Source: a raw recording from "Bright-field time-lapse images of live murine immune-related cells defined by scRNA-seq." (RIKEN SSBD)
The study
Single live mouse cells were filmed in bright field, then isolated by an automated cell picker and profiled by single-cell RNA sequencing, which gave each cell its type. One set covers three cell lines (T cell, leukemia, hematopoietic progenitor); the other covers primary blood CD4+ T, CD8+ T and B cells.

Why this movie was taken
It is one of many recordings in a collection pairing label-free movies with sequencing-defined cell types, and was not chosen for any event. It shows one cell assigned to the T cell line, apparently imaged in a mixture of the three lines (inferred from the file name). No treatment or control is recorded; medium, temperature and substrate are unknown. Nikon Ti2-E, 20x objective, one focal plane, greyscale; brightness is optical contrast and depends on focus, not a reporter. 30 frames, 1 min apart, 0 to 29 min. The field is a 32 x 32 µm crop, enlarged 4x (0.08 µm per pixel as shown; original 0.32 µm), with fixed contrast and no frames dropped or averaged. The crop appears re-centred on the cell each frame (inferred), so travel cannot be read.

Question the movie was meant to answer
What do the outline, size and internal texture of this cell look like over 29 min, and do they change?

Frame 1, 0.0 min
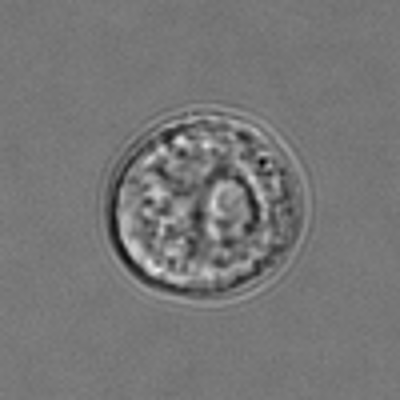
The system is a single cultured mouse T-lineage cell, identified afterward by its transcriptome. A lymphocyte of this kind is enclosed by a plasma membrane over a thin actomyosin cortex, whose tension pulls an unattached cell toward a sphere. Inside, a large nucleus shares the space with mitochondria, lysosomes, lipid droplets and membranes. When chemokine or adhesion signals arrive, T cells typically polarise, with an actin-rich front and a trailing uropod. Nothing here is known to supply such a signal, so the recording asks how stable the cell's shape and interior are when left alone, and whether they carry cues to its identity.

At the start the cell is rounded and unpolarised: its edge is smooth and unbroken, without a protrusion, bleb or cleavage furrow. It spans about 15 µm, far larger than a resting blood T cell (naive human T cells average 209 µm³, or about 7 µm across [PMC10225623]), as suits a growing line. The coarse granular cytoplasm probably reflects crowded organelles, and one compact, high-contrast granule lies near the cortex. The off-centre oval, about 4–5 µm across, could be a large nucleolus, a nuclear lobe or fold, or a vacuole; without a DNA stain I cannot choose. The intact edge and structured interior suggest a living cell, though one frame cannot prove it.

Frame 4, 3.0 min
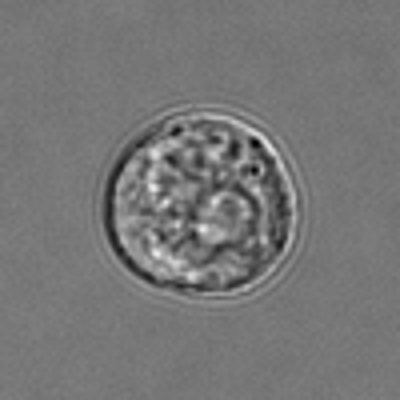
The cell keeps its rounded, unpolarised form while its interior rearranges, so a stable cortex is enclosing mobile contents. Much of the fine granular texture cannot be matched from one minute to the next, yet the oval compartment and the compact granule beside it stay within about a micrometre of their places. That argues against a large in-plane turn of the whole cell. Small organelles are probably being moved by microtubule motors and jostled by thermal and actomyosin-driven motion, though rolling or focus drift could also change which ones are sharp.

The oval becomes rounder, and by 2 min a pale ring with a darker centre, about 2–2.5 µm across, shows inside it and remains at 3 min. A body inside the oval makes a simple clear vacuole less likely and would suit a nucleolus within a nuclear region, but diffraction around a rounded organelle could also give rings, so this remains unproven. More dark granules become distinct under the cortex, one by 2 min and another by 3 min; they may have moved into focus rather than formed. The slightly narrower outline is too small a change to call shrinkage, and no protrusion or bleb has formed.

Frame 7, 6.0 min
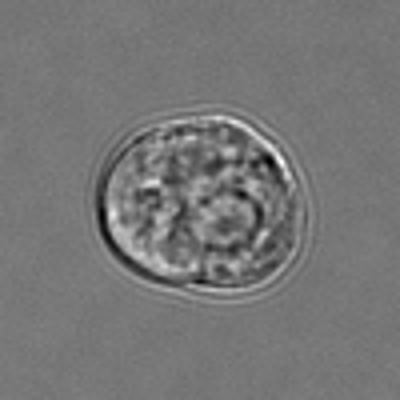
The T cell is no longer holding a near-sphere: its cortex has begun to deform. It stays round through 4 min, develops a flattened shoulder beside the dark subcortical granules at 5 min, and by 6 min is an oval of roughly 16 by 14 µm. A shallow notch now marks the lower margin, and the side nearest the oval compartment bulges gently. Lengthening one axis while narrowing the other suggests a shape change rather than growth. Uneven actomyosin tension, squeezing some regions while weaker ones yield, is a likely cause. This could be early polarisation or a passing cortical fluctuation; tilting of a non-spherical cell could also contribute. The shallow notch alone does not indicate division.

The oval compartment persists with a clearer curved border, so it is not disrupted by the deformation. Two neighbouring granules give way to one dark patch under the shoulder by 5 min, through clustering, overlap or fusion. The earlier "stable cortex" described only the first minutes.

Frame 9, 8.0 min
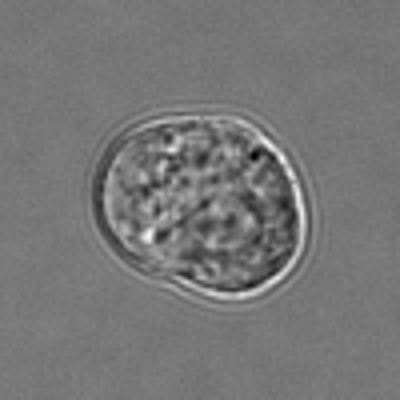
The T cell keeps deforming instead of rounding up, and its body is now stretching, so its cortex is probably under sustained uneven tension. Its long axis grows from about 16 to 17 µm between 6 and 8 min while its width stays near 14 µm, making it about one fifth longer than wide. The shallow notch becomes a clear inward bend by 7 min and is still there at 8 min, while the flattened shoulder softens and then partly returns on the roughly opposite side. The lobe around the oval compartment bulges past the notch. Projected area rises only slightly, which favours redistribution of contents over swelling. A migrating lymphocyte can show a similar waist, but no thin leading edge or uropod is visible. The rim contrast differs on either side of the notch, so the two lobes may also lie at different heights.

The oval compartment's border is sharp at 7 min and fainter by 8 min, when two dark spots show inside and a straight boundary separates it from the coarse granules. That suits a nucleus with nucleoli excluding organelles, making a single nucleolus less likely, but it remains unproven. The dark patch becomes comma-shaped, then compact, while staying under the shoulder.

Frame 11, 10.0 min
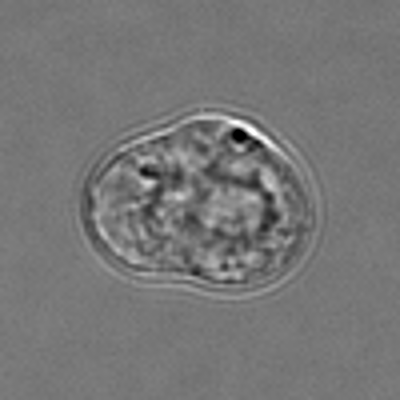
The T cell's cortex reaches its deepest indentation of the recording so far and then shifts the pull to the other side, giving the cell a broad waist. The existing notch deepens sharply at 9 min, to roughly half a micrometre, while the margin opposite straightens. By 10 min that margin has turned concave, just as the notch itself becomes shallower and the flattened flank beside the oval compartment rounds out. The outline lengthens to nearly 18 µm but stays near 14 µm across. Because the indentations deepen and relax at different sites, shifting actomyosin contraction seems more likely than a fixed ring. Cytokinesis is unlikely: no separated chromosome masses appear, and the oval compartment stays in one lobe. The blunt opposite end has a granule-poor margin, perhaps an organelle-excluding actin layer, though polarisation remains unproven.

The compact granule moves about 2 µm along the cortex with the shoulder, suggesting that it is carried by or tethered to it. Its stronger contrast may reflect focus, and would suit a lipid droplet or dense lysosome. The oval has a clear, curved border at 9 min that looks angular by 10 min, possibly from compression or tilting.

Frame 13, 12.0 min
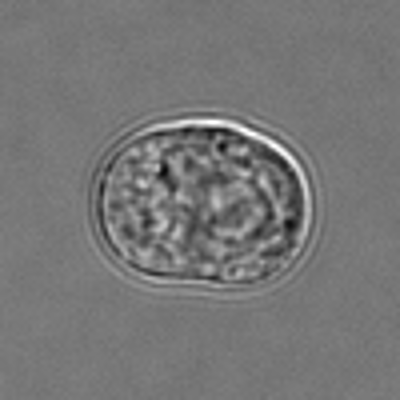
The T cell is relaxing its waist, so the two-sided indentation was a reversible cortical deformation and not progressive furrowing. The newer concavity is nearly straight by 11 min and convex by 12 min, leaving only a slight dent in the opposite margin. The cell does not round up again, however: it shortens by 1 µm at most, to a smoother oval of roughly 16.5 by 13.5 µm, still about one fifth longer than wide. Local tension probably became more even at the waist, letting internal pressure push the margin out, while something continues to hold the cell elongated; tilting could contribute. Its projected area hardly changes.

Granules now reach the formerly clear blunt end, weakening the earlier suggestion of an organelle-excluding front there. The compact granule shifts over a micrometre along the cortex, then appears fainter and slightly deeper, so any tether is loose. The oval compartment rounds up again, favouring temporary compression or tilt. A curved band now lies outside it; if this is the nuclear envelope, the oval could be a nucleolus after all, but a membrane fold or focus fringe is equally possible.

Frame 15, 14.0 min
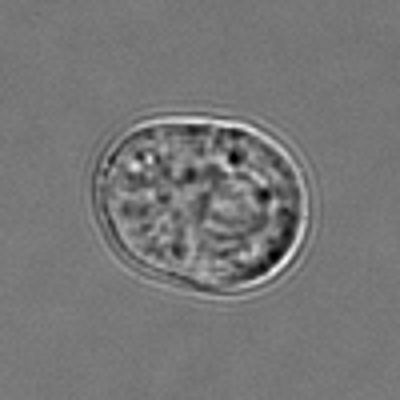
The T cell's cortex deforms unevenly again, so the relaxation at 12 min was a pause and not a return to a stable round state. The outline stays nearly the same at 13 min, with only a shallow dent. By 14 min the flank of the granule-rich lobe has flattened and the lobe around the oval compartment bulges farther beside it. The cell is slightly broader crosswise while its length hardly changes. Shifting actomyosin tension could push the less constrained lobe outward, but tilting would give a similar outline; volume change cannot be judged.

The granule nearest the upper cortex moves about 1 µm inward, supporting a loose tether or none. Another dark spot appears at the oval's edge by 14 min, but its origin cannot be traced. The oval's outer border is a sharp arc at 13 min, then breaks into curved bands. Together with a new dark crescent beneath the neighbouring cortex, this suggests a change in tilt or focus, so the bands do not settle whether it is a nucleus or nucleolus.

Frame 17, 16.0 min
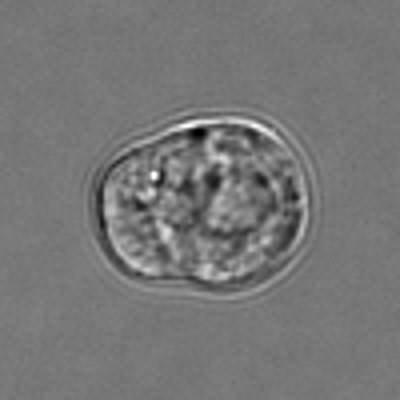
The T cell's cortex forms a second waist, so its contraction shifts around the cell and recurs. At 15 min the flattened flank of the granule-rich lobe deepens into a bend while the opposite margin only flattens. By 16 min that flank has rounded out again, leaving a shallow notch near the waist, and the opposite shoulder has sunk inward. Together these changes swing the long axis by about 25° in one minute while length and width barely change, so one side probably yields as tension rises on the other. In Drosophila fat body cells, which swim without a substrate, irregular actomyosin waves squeeze and elongate or round the cell in this way [PMC12148041]; whether this T cell uses such waves is a guess. Tilting or a partial turn could contribute, and there is still no thin leading edge or uropod.

The oval compartment becomes rounder and clearly bordered at 15 min, then paler and more irregular. A smaller rounded patch appears beside it across the waist by 16 min, and a refractile granule shines in the granule-rich lobe. Lymphoid nuclei usually fill much of the cell, so the oval is small for a whole nucleus; the pair could be nuclear lobes, nucleoli or an organelle cluster, and does not show division. The dark crescent at 14 min is much weaker by 15 min, supporting a change in focus or tilt.

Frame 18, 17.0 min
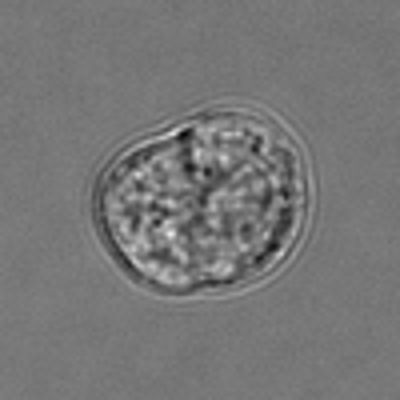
The T cell's second waist persists but becomes more asymmetric. The sunken shoulder sharpens into a distinct bend, the opposite notch stays shallow, and the lobe around the oval compartment bulges outward just past the bend. The granule-rich lobe also rounds out on its far side, so the two lobes are offset and the long axis swings by about another 10°, with length near 17 µm and width near 14 µm almost unchanged. Local actomyosin tension at the bend, with yielding on either side, could produce this. The bulging lobe has a narrow granule-poor rim, but it is blunt and could be a thin or tilted edge, so it does not establish a leading front.

A dark granule sits at the bend and has shifted about 1 µm along the cortex with it, suggesting at least temporary coupling. The oval compartment loses its clear lower border, the smaller patch can no longer be recognised, and the refractile granule vanishes from its place. So many simultaneous changes favour tilt or refocusing over organelle breakdown, and they weaken the reading of the pair as stable nuclear lobes.

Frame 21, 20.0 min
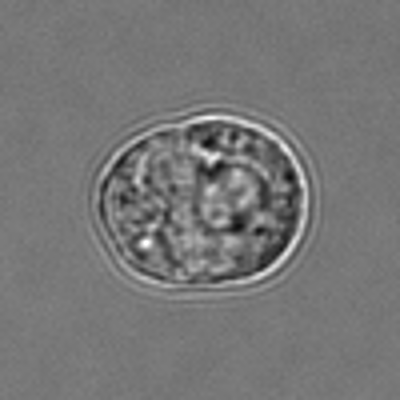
The T cell's second waist relaxes, so this bend, like the first, was a reversible cortical deformation. The lower notch is gone by 18 min, while the opposite bend broadens into a flattened flank that persists through 19 min. By 20 min that flank bulges outward again, leaving only a small dent on an oval of roughly 16.5–17 by 14 µm. Local actomyosin tension probably eased, letting internal pressure round the margin, yet the cell stays about one fifth longer than wide and does not return to a sphere. The rim contrast also changes, so tilt or focus may contribute; projected size shows no clear change.

The oval compartment regains a complete border within one minute and stays visible, about 5–5.5 µm across, confirming that it had not broken down at 17 min. Paler patches now fill it, and dark spots sit against its edge. If these are organelles, they favour a cytoplasm-facing compartment; if they are condensed chromatin, they suit a nucleolus. A refractile granule appears in the opposite lobe at 19–20 min, but cannot be matched to the earlier one.

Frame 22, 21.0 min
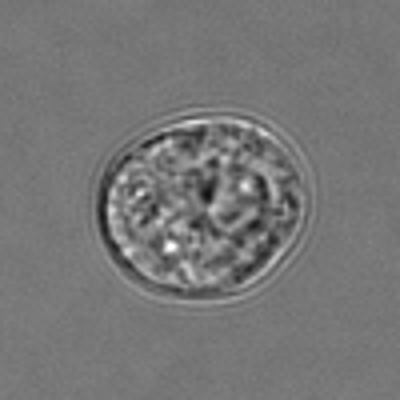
The T cell's cortex finishes smoothing out the second waist, with the last dent gone by 21 min, while the flank below the oval compartment flattens. The outline remains about 16.5 by 14 µm, so the cell is probably redistributing cortical tension again rather than changing volume. The rim turns dark around the granule-rich lobe but stays bright along much of the opposite side, so tilt or a height change may account for part of the new shape.

The oval compartment stays in place but loses its clear upper border, and its lower edge becomes angular beside a dark wedge. This repeats its earlier alternation between rounded and angular, so temporary compression or tilt is more likely than breakdown. A refractile granule, probably the one seen at 20 min, lies about 2 µm farther from the end of its lobe. Motor transport, cytoplasmic flow or slight rolling could move it that far in a minute; its brightness alone does not identify it.

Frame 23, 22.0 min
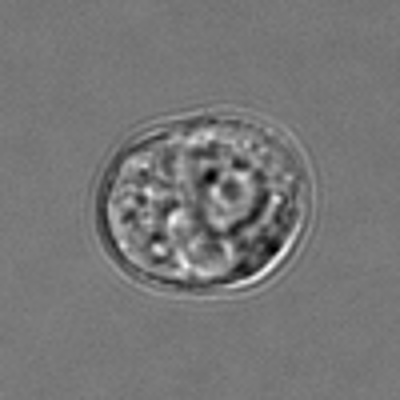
The T cell's cortex moves its uneven tension to another site: the flank below the oval compartment, flat a minute ago, rounds out, while the opposite margin flattens into a very shallow dent between the two lobes. The outline stays near 16.5 by 14 µm, so this is another small redistribution of shape, too slight to call a third waist.

The oval compartment becomes rounded again, with a dark crescent along its lower side and a small dark-centred ring, about 2–2.5 µm across, inside it. A ring of the same size showed inside the oval at 2–3 min, so it probably reflects a lasting structure that comes in and out of focus. The oval's rapid recovery supports tilt or temporary compression at 21 min. If the ring is a nucleolus, the oval would be a nuclear region or lobe, but an organelle in front of or behind it, or diffraction around a rounded body, could look the same. A second rounded outline, 3–4 µm wide, appears near the lower cortex. It could be a vacuole, a nuclear lobe or an organelle cluster coming into focus; formation within a minute is not shown. The refractile granule shifts about 1 µm back toward the end of its lobe, so its motion is not steadily directed.

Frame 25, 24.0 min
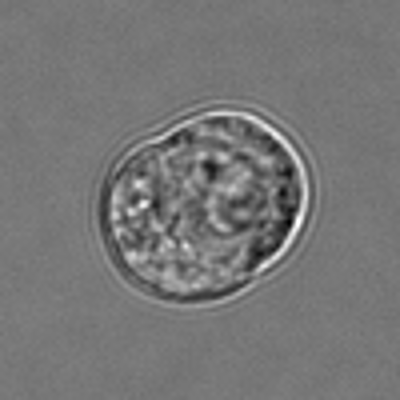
The T cell's cortex forms a third waist: the slight dent I judged too small at 22 min was probably its start. That margin is still nearly straight at 23 min, then bends inward by 24 min, while the lobe around the oval compartment bulges beside it and the opposite flank flattens into a faint dent. The long axis swings by about 15° from 22 to 24 min, but the cell stays near 17 by 14 µm and grows neither longer nor broader by a clear amount, so local actomyosin tension is probably redistributing its contents; a partial turn is also possible. The bulge is blunt, without a thin leading edge. The bright rim now spreads around this lobe, so tilt may contribute.

The oval compartment tapers at 23 min around a persistent, darker-centred ring, which fits a nucleolus in a nuclear lobe but does not prove it. By 24 min its border blurs, the second rounded outline fades and the refractile granule can no longer be identified. Their joint loss as the rim changes favours tilt or refocusing over breakdown.

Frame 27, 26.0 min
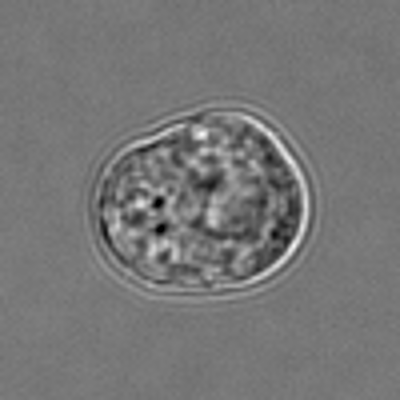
The T cell's third waist holds on one side only, so its cortical tension is still uneven. The upper margin stays straight to slightly concave between the two lobes through 26 min, while the faint dent opposite becomes flat at 25 min and then rounds out. By 26 min the oval-bearing lobe forms a blunt shoulder with a flattened outer flank, and the long axis has swung back by about 15° with no narrowing of the cell. Contraction is probably shifting around the cortex rather than closing a ring, though tilt may contribute.

A dark patch beside the oval compartment persists throughout, moving only about 1 µm, which argues against a large roll. At 25 min a pale arc separates the coarse granules from a broader area around the oval; it could be a nuclear edge, with the oval as a nucleolus, but it is unclear by 26 min. The inner ring also fades, which refocusing alone could cause, so it neither supports nor excludes a nucleolus. Two sharp dark granules appear in the opposite lobe as its rim changes contrast, so they probably came into focus or reversed contrast rather than formed.

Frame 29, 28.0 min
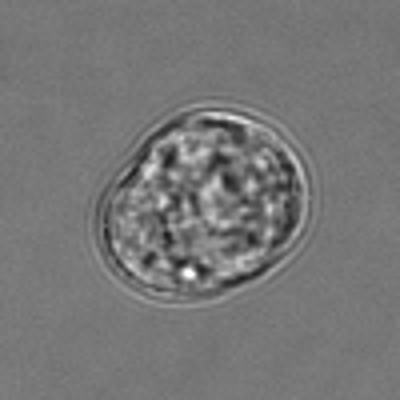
The T cell's cortex draws inward on two sides again, so its third waist, one-sided at 26 min, has spread rather than relaxed. The upper dent persists at 27 min. By 28 min it lies nearer the tip of the granule-rich lobe and the opposite flank, still rounded a minute earlier, has straightened into a faint dent. Most of the reshaping therefore falls in the last minute. The long axis swings by roughly 20° with little change in size, while the oval region and neighbouring dark spots stay within about 1–2 µm of their places. Shifting actomyosin tension could do this, but a partial turn of the cell cannot be excluded. Both lobes stay blunt, so this establishes neither polarisation nor division.

The oval shows a smaller rounded core at 27 min, then loses a clear border. Dark bands appear beneath both indented margins, so tilt or focus probably contributes. The paired dark granules fade, and a refractile granule appears near the lower cortex at 28 min, with no traceable path linking them.

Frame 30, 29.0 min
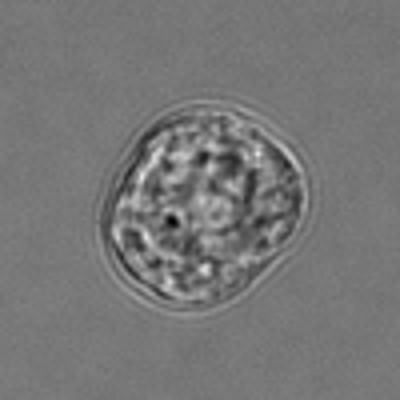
The T cell's cortex lets the third waist out on one side, so this indentation also reverses without becoming a cleavage furrow. The dent near the tip of the granule-rich lobe is almost straight by 29 min, while the opposite flank keeps a shallow bend and the outer shoulder of the oval-bearing lobe flattens. The long axis swings by about another 15° in the same direction, and the cell stays near 16.5 by 14 µm. Actomyosin tension has probably shifted again, though tilt or a partial turn of the whole cell may contribute.

A small pale ring is visible again in the oval region, modestly reviving the nucleolus reading, but its border is incomplete. The refractile granule dims and lies over 1 µm away, while a dark, haloed granule stands out in the granule-rich lobe; refocusing could explain both.

Over 29 min, the cell changes from nearly round to a lasting oval, about 2 µm longer and slightly narrower than at the start, while its outline repeatedly dents and its texture reshuffles. That activity supports a living cell, without visible division or a recognisable front and rear, but one cell cannot show which features identify a T cell line.

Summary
A lymphoid cell's outline is set by a thin actomyosin cortex working against internal pressure. Even tension rounds the cell, while local differences in tension dent one region and let another yield [PMC6080608]. Inside, motors, cytoplasmic flow and thermal motion stir the organelles around larger compartments. Neither cortex nor motors are labelled, so this mechanism is inferred.

This T-lineage cell stayed nearly round, about 15 µm across, until 4 min. It then developed a shoulder (5 min) and a notch (6–8 min) that was deepest at 9 min, and stretched to nearly 18 by 14 µm. A two-sided waist (10 min) relaxed by 12 min, but the cell stayed about one fifth longer than wide to the end. A second waist formed at 15–17 min and smoothed out by 21 min. A third began around 22–24 min, became two-sided at 28 min and was releasing on one side at 29 min. From 15 min the long axis also swung back and forth by 10–25° at a time. Granules reshuffled from minute to minute, while an oval region recurred in one lobe with a changing border. No separation into daughters, bleb, thin leading edge or recognisable front and rear was visible. Tilt, partial turning and focus probably contributed to some changes.

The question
The movie answers this partly. Outline is answered best: the cell is smooth and round at 0 min, waisted at 9–10 min, asymmetrically bent at 17 min, a smoother oval at 22 min and irregular again at 29 min. One change lasts: the aspect ratio rises from about 1.0–1.1 in the first 5 min to a peak near 1.3 at 11 min, then stays near 1.2. Projected area ends within about a tenth of its start, with no steady growth or shrinkage, but one focal plane cannot give volume. The texture stays coarse and granular while its details change. The oval is clear at 0 and 22 min and poorly bordered at 17 min, so real rearrangement and refocusing cannot be fully separated. In the other recordings checked, three T-line cells were of similar or slightly smaller size and also deformed, some with thin protrusions or sharper corners that this cell lacks. One leukemia cell and one progenitor were clearly smaller. Whether any of this distinguishes a T cell line needs many cells of each type.

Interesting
1. The cell elongated within about 6 min and did not round up again, while waists came and went on top of that oval. I count three, roughly 7–14 min apart, but the dents are only about half a micrometre deep or less and run into one another, so the count is approximate. Shifting actomyosin contraction could cause this, perhaps as exploratory shape change: in swimming Drosophila fat body cells, irregular actomyosin waves elongate or round the cell [PMC12148041]. I am confident of the elongation and deformations and only moderately of the cause. Cortical actin and myosin reporters, myosin inhibition and z-stacks would test it, and uncropped, longer recordings would show whether the cell travels or has a rhythm.

2. The oval region recurs in the same lobe, sometimes with a dark-centred inner ring about 2–2.5 µm across (2–3 and 22–23 min, fainter at 29 min). Its return at the same size suggests a lasting body that passes in and out of focus. It could be a nucleolus in a nuclear lobe, or the oval itself could be a nucleolus or an organelle-rich compartment. My confidence in any identity is low. A live DNA dye with nucleolar and envelope markers would decide.

3. Dark granules sometimes sat at deforming cortex (10 and 17 min) and shifted along with it. Transient cortical coupling is possible, but chance or focus could explain it, so confidence is low. Lipid-droplet and lysosome dyes, tracked in three dimensions with cortical actin, would test this.

